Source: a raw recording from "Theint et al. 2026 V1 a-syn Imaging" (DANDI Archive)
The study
Lewy body dementias involve alpha-synuclein aggregates in cortical neurons and impaired visual perception. The authors inject primary visual cortex (V1) of Thy1-jRGECO1a mice with alpha-synuclein pre-formed fibrils, which seed aggregates, or a control solution, and image the awake mice through a cranial window over the following months.

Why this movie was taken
It is one of many recordings of spontaneous and visually evoked activity; nobody chose it for what it shows. The mouse, awake and head-fixed, faces a black screen 5 months after injection; the file does not say which injection. Upper layers of V1; exact depth not given. jRGECO1a brightens when neurons fire; it does not report aggregates. Left: fluorescence, fixed contrast. Right: same field, dF/F above each pixel's 30th percentile, 0% black to 126% white, smoothed; faint flickering grain is photon noise. Four raw frames (10 Hz) are averaged per frame, about 0.4 s, so fast events are blurred. Clip 0 to 59.6 s, an excerpt (raw frames 1281-1880 of 3000). Pixels 1.1 µm. Frames were rigidly aligned; motion in depth remains and bleaching is uncorrected.

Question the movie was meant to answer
How much spontaneous activity do V1 neurons show at this time after injection, in which cells and when?

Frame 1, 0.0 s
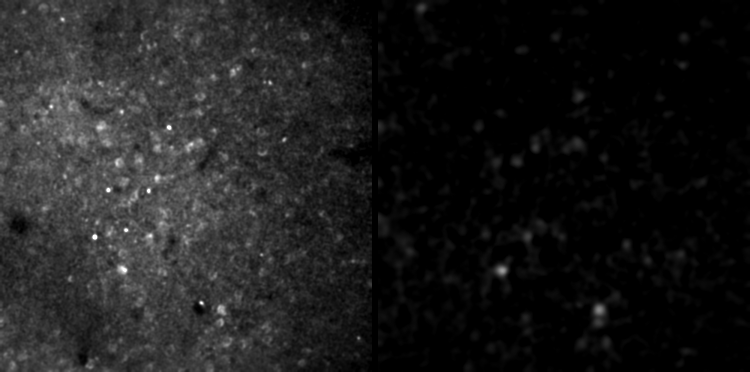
These are upper-layer neurons of the visual cortex in an awake mouse facing darkness, so whatever they fire now comes from ongoing cortical and thalamic input and behavioural state rather than images. Thy1 drives jRGECO1a mainly in excitatory pyramidal cells (PMC6181368). Spikes open voltage-gated calcium channels, and calcium binding brightens the sensor. In other Thy1-jRGECO1a mice the signal halves within about 0.1-0.2 s of the last response peak (PMC6181368), so each flash stands for a very recent spike or burst. Many somata appear as rings because the sensor is largely kept out of the nucleus. The haze between them is neuropil, the mesh of dendrites and axons, and the dark gaps are probably blood vessels. Seeded alpha-synuclein could alter synapses and excitability, but this mouse's injection is unknown and aggregates are not visible here.

At this moment the network is mostly quiet. Two spots stand well above baseline: a compact bright cell body and a soma beside one of the dark, vessel-like gaps, with a fainter neighbour touching it. Several other cells are weakly raised, close to the noise. Most of the small, intense puncta show no dF/F signal, so they are not firing cells. They are probably sensor packed into lysosomes, a known habit of jRGECO1a (PMC4846379), or autofluorescent lipofuscin.

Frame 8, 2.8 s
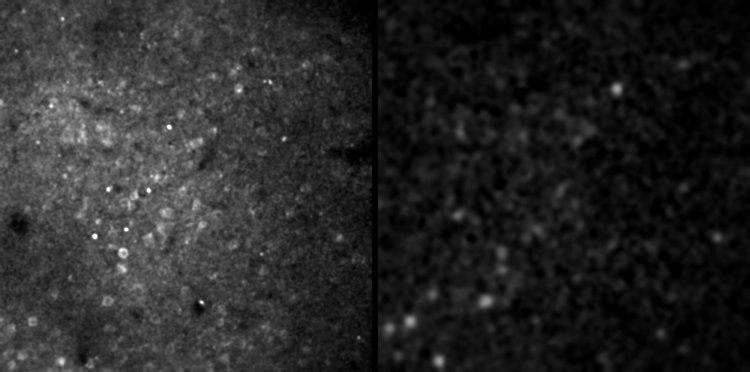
The network is firing sparsely and asynchronously, with different neurons taking brief turns while the field as a whole stays near baseline. Both cells active at the start have faded by 0.4 s. A soma near them begins to brighten then, becomes the strongest responder at 0.8 s, is still nearly as strong at 1.2 s, is weaker by 1.6 s and is largely gone by 2.0 s. A plateau that long, in a sensor this fast, fits a spike train of roughly a second rather than one short burst. Another neuron, in the upper part of the field, is raised at 0.4 s, nearly baseline at 0.8 s and raised again from 1.6 to 2.4 s, so it probably fired more than once.

By 2.8 s several somata scattered near the lower left margin are active together, one already weakly raised at 2.4 s, along with a distant cell in the upper tissue. They may share an input, but one coincidence cannot show it. The neuropil rises faintly at 0.4 and 2.8 s, perhaps from synaptic activity; the non-firing puncta hold their contrast, so movement in depth is a less likely cause.

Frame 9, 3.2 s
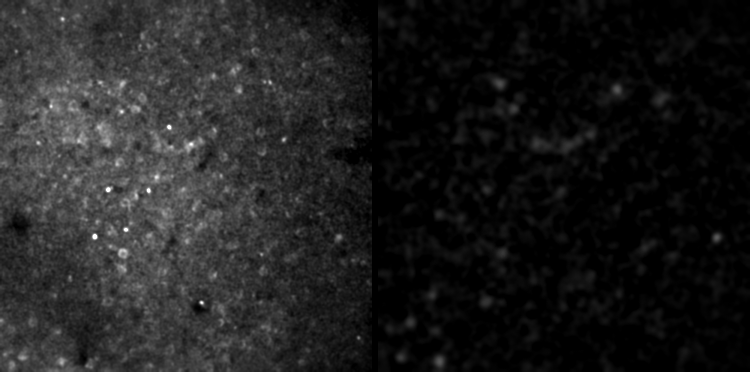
The group of neurons near the lower left margin is falling back toward baseline together: each is still faintly raised at 3.2 s but well below its level at 2.8 s. The upper cell that was active with them has also roughly halved, while a neuron near the right margin, weakly raised at 2.8 s, holds its signal, so it may have kept firing or fired again. A few somata in the upper left and a short band of tissue below them rise weakly, too little to call firing.

The fade is about what this fast sensor should show once spiking stops. The neuropil darkens across the field at the same time, as if shared synaptic drive were ending. The non-firing puncta keep their contrast and the pattern of resting cells still matches the usual one, so a shift of the focal plane is not needed to explain the change. The joint rise and fall of the lower left cells therefore remains compatible with a shared input, without showing one.

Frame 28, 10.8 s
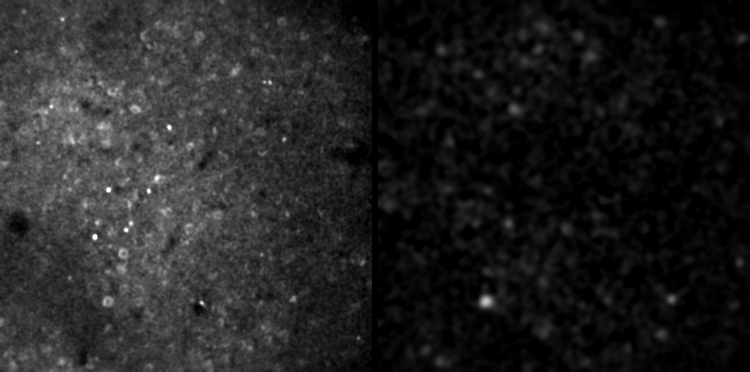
The network keeps its sparse firing, with activity moving from cell to cell, apart from one brief joint rise. A soma in the central cluster is moderately active at 4.4 s. At 4.8 s about nine scattered neurons are raised at once, strongest at the lower left corner and right of centre, and the neuropil rises with them; by 5.2 s most have faded. At 5.6 s a near neighbour of the first soma is the brightest, with a weaker cell just above it. At 7.2 s three other somata stand out, two lying near each other below the cluster and one at lower left. All three have largely faded by 8.4 s, as expected once short bursts end.

One ring-shaped neuron in the lower left returns: faint at 3.2 s, clearly active at 8.4 s, near baseline at 9.6 s and the strongest cell at 10.8 s. It probably fires repeated bursts, perhaps because of its own excitability or recurrent input.

The neuropil also rises diffusely at 8.4 s and drops within 0.4 s. The non-firing puncta stay steady through these swings, so shared synaptic drive or arousal explains them better than movement in depth.

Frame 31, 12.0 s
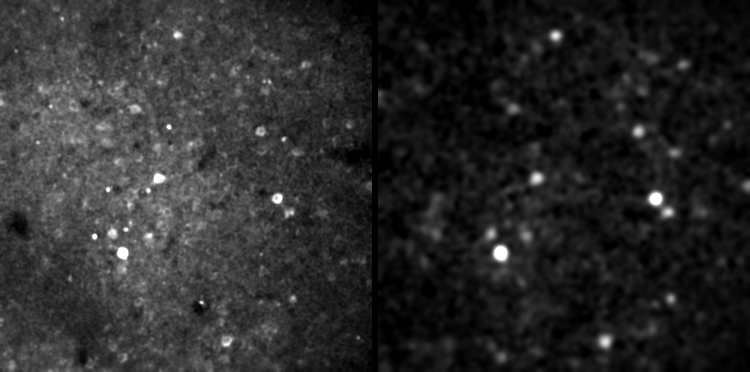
The network moves from scattered single-cell firing to a brief joint activation, the most coordinated event so far. The ring-shaped neuron in the lower left fades by 11.2 s as two upper cells take over. At 11.6 s a cell on the right becomes active and two adjoining neurons begin to rise. By 12.0 s one of that pair is intensely active, and about ten more somata have risen across the field. The strongest, in the central cluster, goes from near baseline to the top of the dF/F scale within 0.4 s, probably a strong burst.

That cell was already a sharp resting ring, so refocusing cannot explain its jump, and the non-firing puncta keep their contrast, which makes a change of focus an unlikely source of the weaker rises too. The neuropil rises by roughly a tenth, which fits shared synaptic input, perhaps from recurrent excitation or arousal. Onsets are staggered, with the right side leading, but one event does not establish a spreading wave or abnormal excitability.

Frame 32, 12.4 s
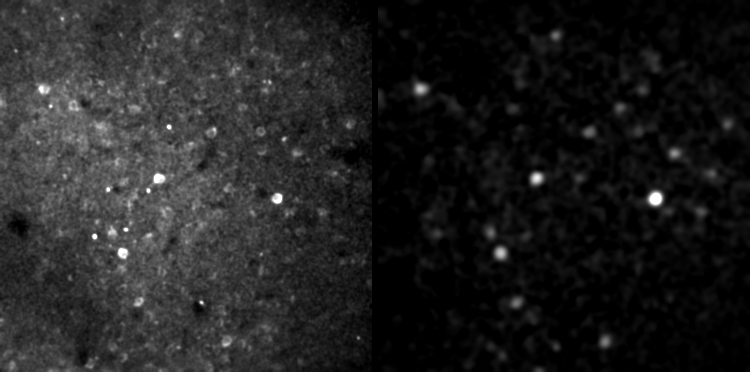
The joint activation is already thinning out, and firing is again carried by a changing subset of neurons. The strongest cell in the central cluster has dropped below its peak, and several others recruited at 12.0 s have faded, as expected if their bursts ended and calcium is being cleared. The intense neuron on the right stays at the top of the dF/F scale while its adjoining partner falls almost to baseline, so the two are not locked together; the first probably kept firing. Another central-cluster soma also holds its signal.

Meanwhile a soma in the upper left brightens strongly, and weaker ones rise below the cluster and in the upper middle. These late risers are scattered, which gives no support for a wave sweeping from the right.

The neuropil falls across the field, consistent with brief shared drive ending. The non-firing puncta are unchanged, so this is a fall in activity rather than a loss of focus.

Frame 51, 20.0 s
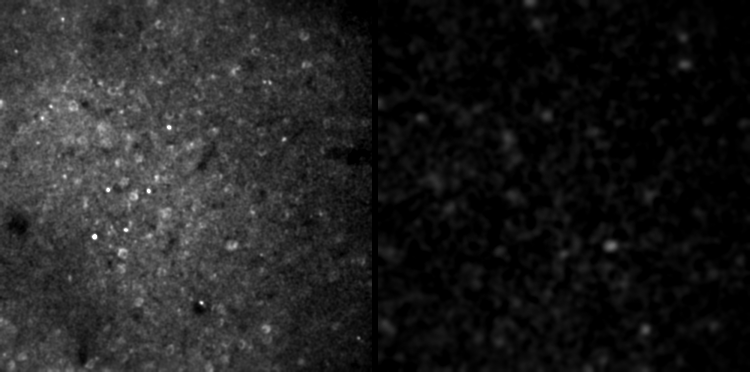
The joint activation fires a second time before giving way to sparse firing. At 13.2 s about a dozen neurons are active and the neuropil rises again, with two cells, one in the central cluster and one in the upper middle, jumping near the top of the dF/F scale; by 13.6 s nearly all are quiet. The intense neuron on the right stays at the top of the scale throughout, from 12.0 to 13.6 s, and reaches baseline only after 14.4 s, so it must have spiked almost continuously.

A smaller regrouping follows at 14.4-14.8 s: a neuron down and left of the intense one becomes the strongest, and two central-cluster somata rise again as the neuropil recovers. The new leader falls to about a fifth of its peak by 15.6 s and fires again at 16.0 s with an upper-left cell, so it bursts repeatedly.

Then single cells dominate: one below the cluster at 17.6-18.0 s, after its turn at 12.4-13.2 s, and others at 18.8 s. By 20.0 s the network is nearly quiet, with the 14.8 s leader weakly active once more. Some neurons fire repeatedly while most stay silent.

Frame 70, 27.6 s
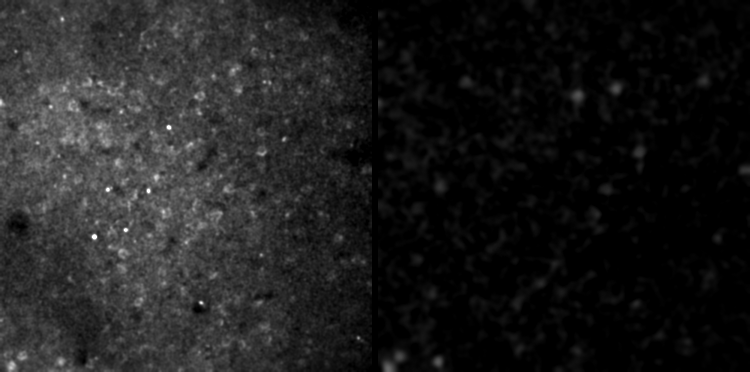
The network alternates between brief group firing and silence, about every two seconds, with membership that changes but partly repeats. From 20.8 to 21.6 s almost no soma is active and the neuropil sinks. At 22.4 s the neuropil rises and about ten neurons, mainly in the left and central tissue, fire together. They are nearly all down by 22.8 s, and the neuropil reaches the lowest level so far at 23.2 s. A smaller, mostly different set in the right and central tissue fires at 23.6-24.0 s, silence returns at 24.8-25.2 s, and a third group fires at 26.0-26.4 s, mainly in the lower and right-hand tissue.

One strong central neuron and a lower-left neuron take part in the first and third groups, and the repeat-firing cell from 14.8 and 20.0 s joins the second and third. The non-firing puncta keep their contrast through rises and falls, so these are changes in activity. Fluctuating recurrent or arousal-linked drive probably recruits whichever cells are near threshold, then withdraws.

By 27.6 s little remains except weak upper cells and a lower-left margin group, one member of which was active at 24.0 s.

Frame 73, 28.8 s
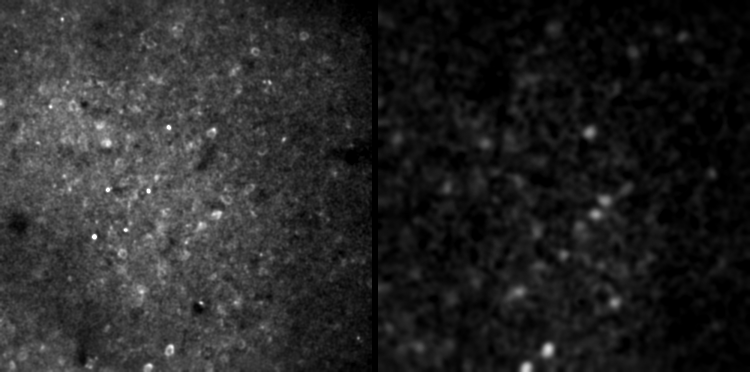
The network climbs out of near-silence into another staggered recruitment, with one set of neurons handing over to the next within a second. The lower-left margin group fades as a soma beside a dark, vessel-like gap begins to rise at 28.0 s. That soma reaches the top of the dF/F scale at 28.4 s and drops to roughly half by 28.8 s, which fits a short burst followed by calcium clearance.

Scattered upper and right-hand cells join it at 28.4 s, and most then weaken. By 28.8 s two neighbouring neurons in the central cluster have risen just as a cell next to them fades, and other somata are active lower down. At the bottom margin, one cell already active at 28.4 s is joined by a brighter neighbour.

The neuropil also rises at 28.8 s, perhaps from renewed shared input. Resting rings change too, so movement in depth may add to the weaker rises, though the large puncta stay bright. Activity shifts downward overall, but one such sequence does not establish a wave.

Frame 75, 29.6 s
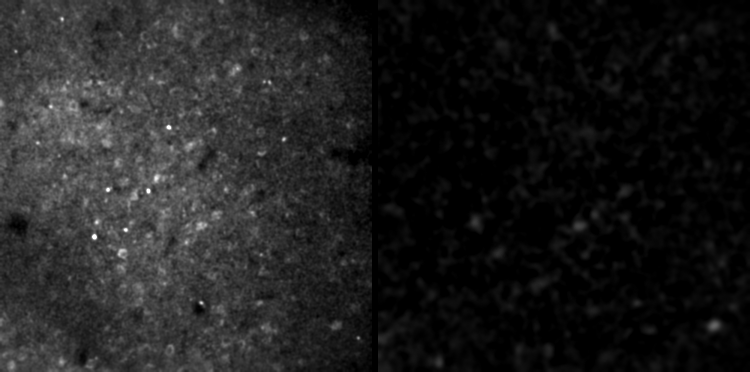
The recruitment collapses within a second into near-silence, after a last handover between neighbouring neurons. In the central cluster at 29.2 s, the upper member of the active pair is back near baseline and the lower one is fading, while a third adjoining soma, only weakly raised at 28.8 s, becomes the strongest of them. A ring-shaped neuron to their lower left becomes moderately active, and a soma lower down rises as its neighbour fades. The brighter bottom-margin cell stays strongly active while its partner drops out, so even adjacent cells fire on separate schedules.

By 29.6 s these cells are at or near baseline, leaving one moderately active neuron at the lower right that was quiet before. The neuropil falls in both steps, consistent with shared drive withdrawing. The bottom-margin cell loses most of its signal in 0.4 s, which is what a sensor that halves in 0.1-0.2 s in such mice (PMC6181368) should do once spiking stops. The non-firing puncta keep their contrast, so the shutdown is probably real rather than sharpened by a change of focus.

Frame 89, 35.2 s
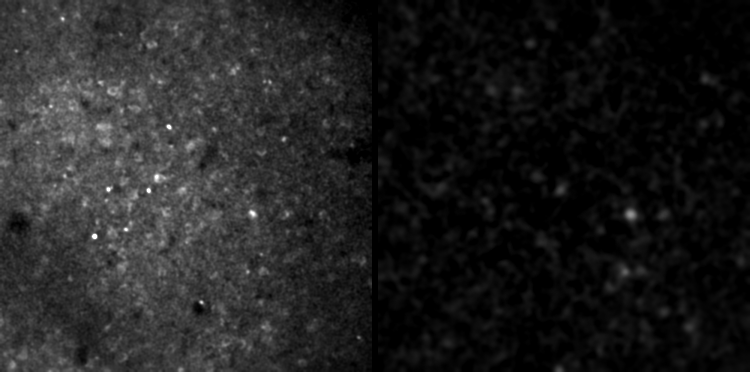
The network moves through brief, mostly single-cell turns of firing, then one broader recruitment. After 29.6 s an upper-right neuron fires at 30.4 s, the repeat-firing cell below the cluster at 31.2 s and a cell near the bottom margin at 31.6 s. A lower-left neuron is weakly raised at 30.4 s, back at baseline by 31.2 s and the strongest at 32.4 s along with a near neighbour, so it probably fired in separate bouts.

Near-silence returns at 33.2 s, apart from tissue beside the right-hand vessel-like gap. At 33.6-34.0 s several neurons fire together as the neuropil rises: a soma in the central cluster reaches nearly the top of the dF/F scale, an upper-left cell is strong for both frames, and one at the upper margin joins. At 34.4 s a soma beside the right-hand gap is intensely active and the lower-right neuropil brightens locally, consistent with shared local input.

That soma roughly halves by 34.8 s and is near baseline by 35.2 s, a decay fully explained by calcium clearance. A compact right-of-centre spot, raised since 34.4 s, is then the strongest signal. The non-firing puncta are steady, so the fading needs no change of focus.

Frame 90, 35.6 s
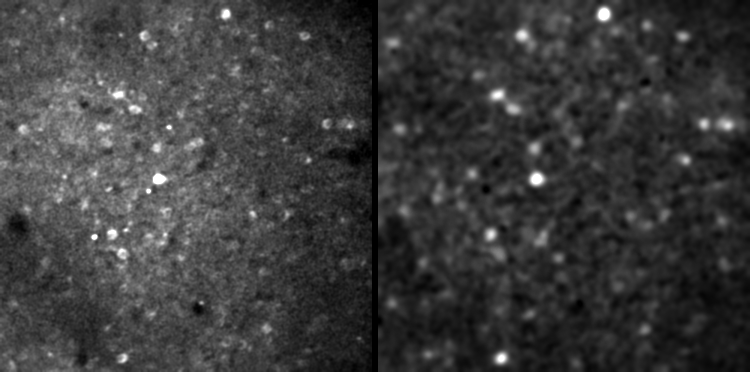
The network jumps from near-silence into its broadest joint activation so far, well beyond the one at 12.0 s. Within 0.4 s, a central soma, one near the upper margin and one near the bottom reach or approach the top of the dF/F scale. Adjoining pairs in the upper left and at the right margin rise with them, and about 25 cells stand clearly above a neuropil that has itself risen about 20%, twice as far as at 12.0 s. Five of the active cells, including both pairs, also fired between 33.6 and 34.4 s, though so broad an event would include many by chance. Widespread synaptic drive, from recurrent excitation or a change in arousal, probably recruits cells already near threshold; any order is hidden within the 0.4 s averaging.

The focal plane clearly shifted too: the non-firing puncta lose about a third of their contrast, for the first time. The mouse probably moved. Yet in darkness running excites only a minority of upper-layer excitatory neurons (28% in PMC5030095), so movement alone need not produce this. The shift may inflate weaker rises, but the strongest somata probably fired. The right-of-centre spot at 35.2 s is compact and now weaker, so whether it is a firing cell stays uncertain.

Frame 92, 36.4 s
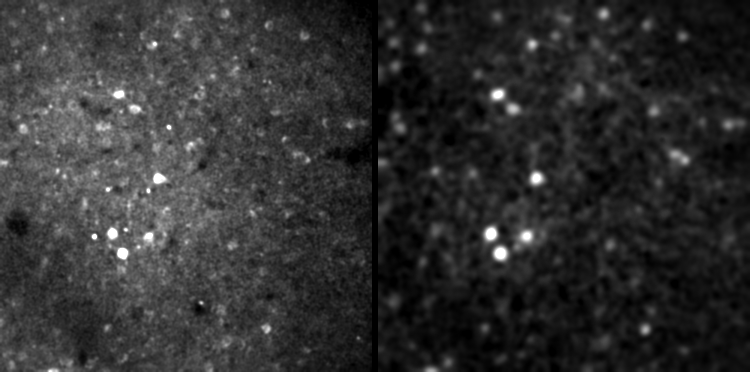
The broad joint activation holds for a second frame, then begins to narrow as local recruitment continues. At 36.0 s as many cells are active as at 35.6 s and the neuropil is nearly as high. Below the central soma, an already strong cell reaches the top of the dF/F scale by 36.0 s as its lower neighbour climbs from moderate signal to the same level; a third neuron nearby rises then and is at the top by 36.4 s. Recurrent excitation or common input could explain this staggered order, but proximity does not show that they are connected.

The central soma and upper-left pair stay active, and in a sensor this fast that means continued spiking. Other cells leave at different times: the one near the bottom has lost a third of its signal by 36.0 s and most of it by 36.4 s, the upper-margin cell is only partly down by 36.4 s, and a lower-right neuron peaks briefly at 36.0 s.

The neuropil falls by 36.4 s. The non-firing puncta recover most of their contrast at 36.0 s, so the focal plane has largely returned, while the strong cells stay bright: their firing is real.

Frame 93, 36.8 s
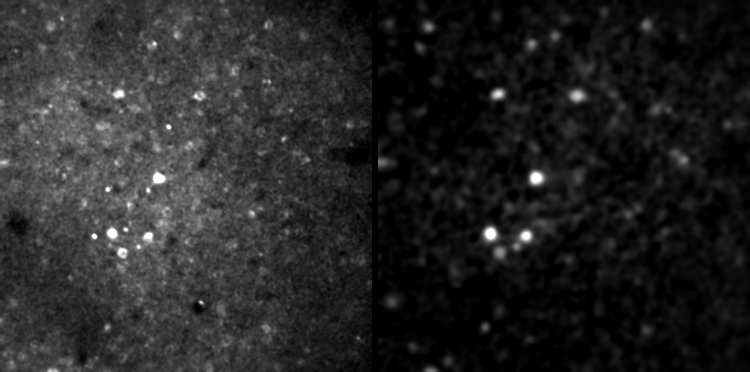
The joint activation keeps narrowing to a few persistently active neurons as neighbouring cells part ways. The central soma and two of the three neurons below it stay near or at the top of the dF/F scale, now more than a second after the central soma jumped, so they are still spiking; this sensor would have faded otherwise. Their lowest neighbour drops from the top of the scale to about half of it within 0.4 s. It remains a sharp ring, so this looks like a burst ending and calcium being cleared rather than loss of focus.

In the upper left pair, one member fades to near baseline while the other weakens only modestly. Meanwhile a ring-shaped upper-middle neuron, only weakly raised in the frames before, becomes clearly active, a late recruit as the neuropil falls further. The right-margin and lower-right cells fade with the neuropil. The small spot among the lower cells coincides with a punctum and is not good evidence of firing.

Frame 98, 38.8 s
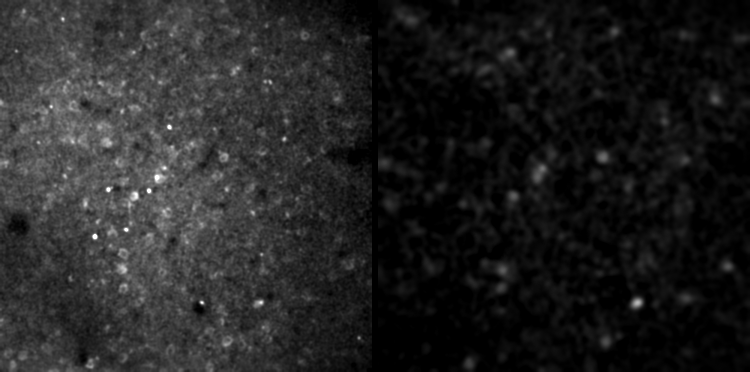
The joint activation dies down, rebounds briefly and ends as its longest-firing member shuts down. The central soma stays at the top of the dF/F scale through 38.0 s, about 2.4 s after its jump, so it must have kept spiking or bursting repeatedly. It is slightly lower at 38.4 s and less than half by 38.8 s, as expected when spiking stops and calcium is cleared.

Other members do not share this persistence. By 37.2 s the neuropil is back at its usual level and the upper-left cells have mostly faded, while one of the two strong cells below the central soma is still well raised and the other is low. Then a second, smaller wave of recruitment comes: at 38.0 s that low cell, the lowest neighbour and an upper-left cell rise again, new cells join near the upper and lower margins, and about fourteen neurons are active. The neuropil follows, peaking at 38.4 s. The non-firing puncta hold their contrast, so renewed spiking under fluctuating drive explains these returns.

A compact cell below and left of the central soma rises at 38.4 s, and by 38.8 s a lower-right neuron, raised just before, is the strongest.

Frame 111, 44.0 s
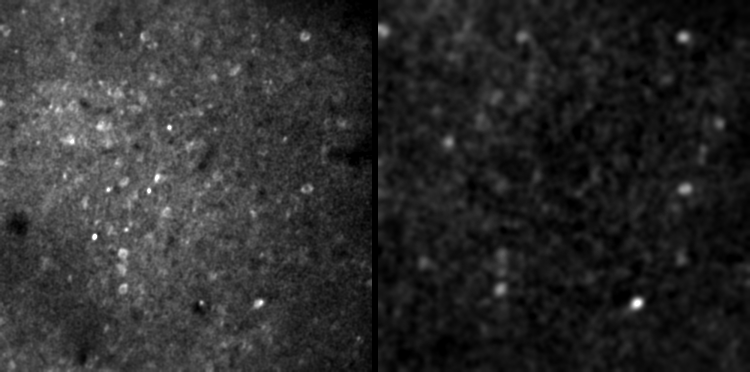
The network falls almost silent again, then resumes firing passed among a few neurons as the neuropil climbs. At 39.6 s the neuropil drops across the field while the puncta stay bright, consistent with shared drive withdrawing. Yet one soma right of the central cluster, strongly active at 39.2 s, stays raised, and another near the bottom margin is fading. The first is still raised at 41.6 s; its near neighbour, weakly raised at 40.4 s, takes over by 42.4 s, another separate schedule between adjacent cells.

The central soma that outlasted the 35.6 s event fires again, at the top of the dF/F scale at 40.8-41.2 s and once more at 43.2 s, with only partial decay between, so it is one of the most persistent cells here. It has largely faded by 44.0 s. A right-margin neuron, active at 40.4 s, returns then, and the lower-right neuron from 38.8 s becomes the strongest.

At 44.0 s the neuropil reaches its highest level since the 35.6 s event, with about seven cells active. Some puncta dim in that frame, as they did at 35.6 s, so the mouse may have moved as drive rose, and the focus shift may add to the weaker changes.

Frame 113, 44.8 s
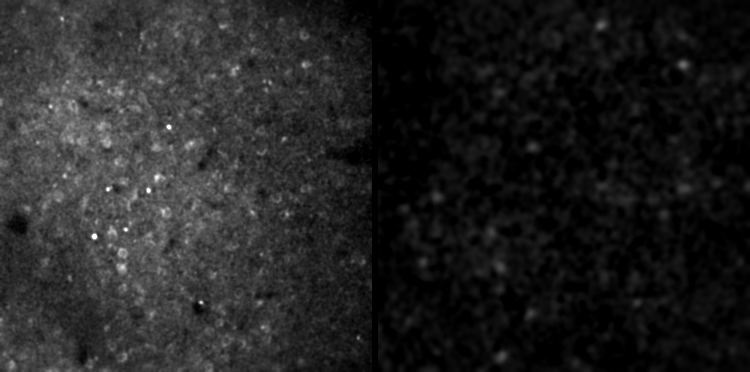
The network drops from the neuropil peak at 44.0 s back to quiet within 0.8 s, with a short handover between neighbours on the way. In the upper right, the neuron active at 44.0 s weakens by 44.4 s as the cell just below it becomes strong, again showing nearby cells firing on separate schedules. A central soma also rises moderately then, while the right-hand neuron and the lowest of the stacked lower-left cells fade, consistent with bursts ending and calcium being cleared. The lower-right neuron stays strongly active, so it probably received more spikes.

By 44.8 s only the upper-right cell remains moderately raised. The neuropil has fallen to its usual level, as if the extra shared drive were withdrawn, without sinking into the deep lows seen earlier. The lower-right neuron loses most of its signal in this last 0.4 s, which is within the range of this fast sensor. The non-firing puncta, dimmed at 44.0 s, are back to normal contrast by 44.4 s, so the focal plane had already returned and this shutdown is probably real.

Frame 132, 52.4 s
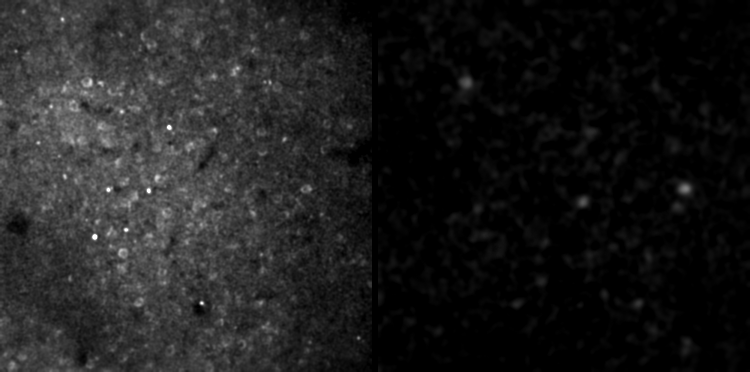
The network fires a compact burst sequence, falls into deep quiet broken by one cell, then reactivates with mostly different cells. From 45.2 to 46.4 s about six widely spaced neurons are active at a time, with staggered onsets and little neuropil rise, so strong spiking in a few cells need not bring much of the local mesh with it. The central soma and a right-hand neuron lead; the latter stays strong until 46.4 s, so it kept spiking.

By 47.2 s these cells are near baseline. At 48.4 s the neuropil rises and a lower-left ring-shaped neuron fires, only for both to collapse within 0.4 s; the same cell fires again at 49.6 s. At 50.0 s almost nothing is active and the neuropil is again very low. The puncta keep their contrast, so shared synaptic drive has probably withdrawn, perhaps with a change in arousal. Bleaching cannot be the cause, because the neuropil recovers by 51.2 s.

With that recovery another right-hand neuron reaches the top of the dF/F scale, and at 51.6 s two more cells fire strongly, one in the upper middle and one below the cluster. All are down or falling by 52.0 s. At 52.4 s the right-hand neuron is rising again, from renewed spikes.

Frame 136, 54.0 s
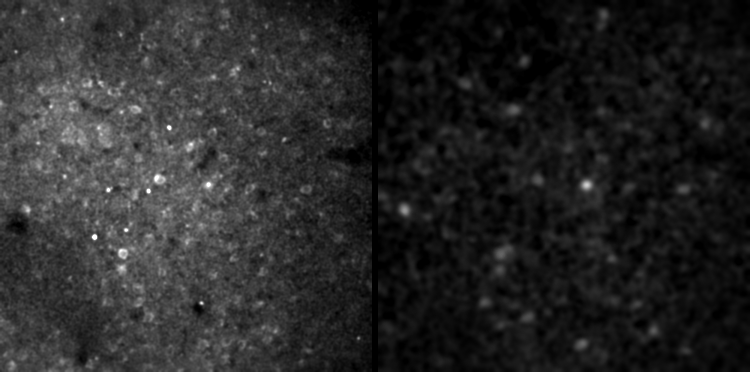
The network shows one renewed burst, a brief collapse into quiet, then a diffuse, weak recruitment. The right-hand neuron, rising again at 52.4 s, climbs close to the top of the dF/F scale at 52.8 s. Its ring was already visible, so renewed spiking is more likely than refocusing. The upper-left soma stays raised through 53.2 s beside a newly active neighbour, while a lower-right cell responds briefly.

By 53.6 s these cells and the neuropil have dropped almost to baseline. The right-hand neuron decays over two frames, about as calcium clearance predicts, and the non-firing puncta keep their contrast, so this silence is probably a real pause in drive.

At 54.0 s the neuropil rises broadly, perhaps from shared drive, as a left-margin soma beside a vessel-like gap and several weaker cells appear. The strongest signal, right of centre, is compact rather than ring-shaped. The known puncta do not brighten with it, which makes a firing cell or a stout process more likely than a refocused punctum, without settling it.

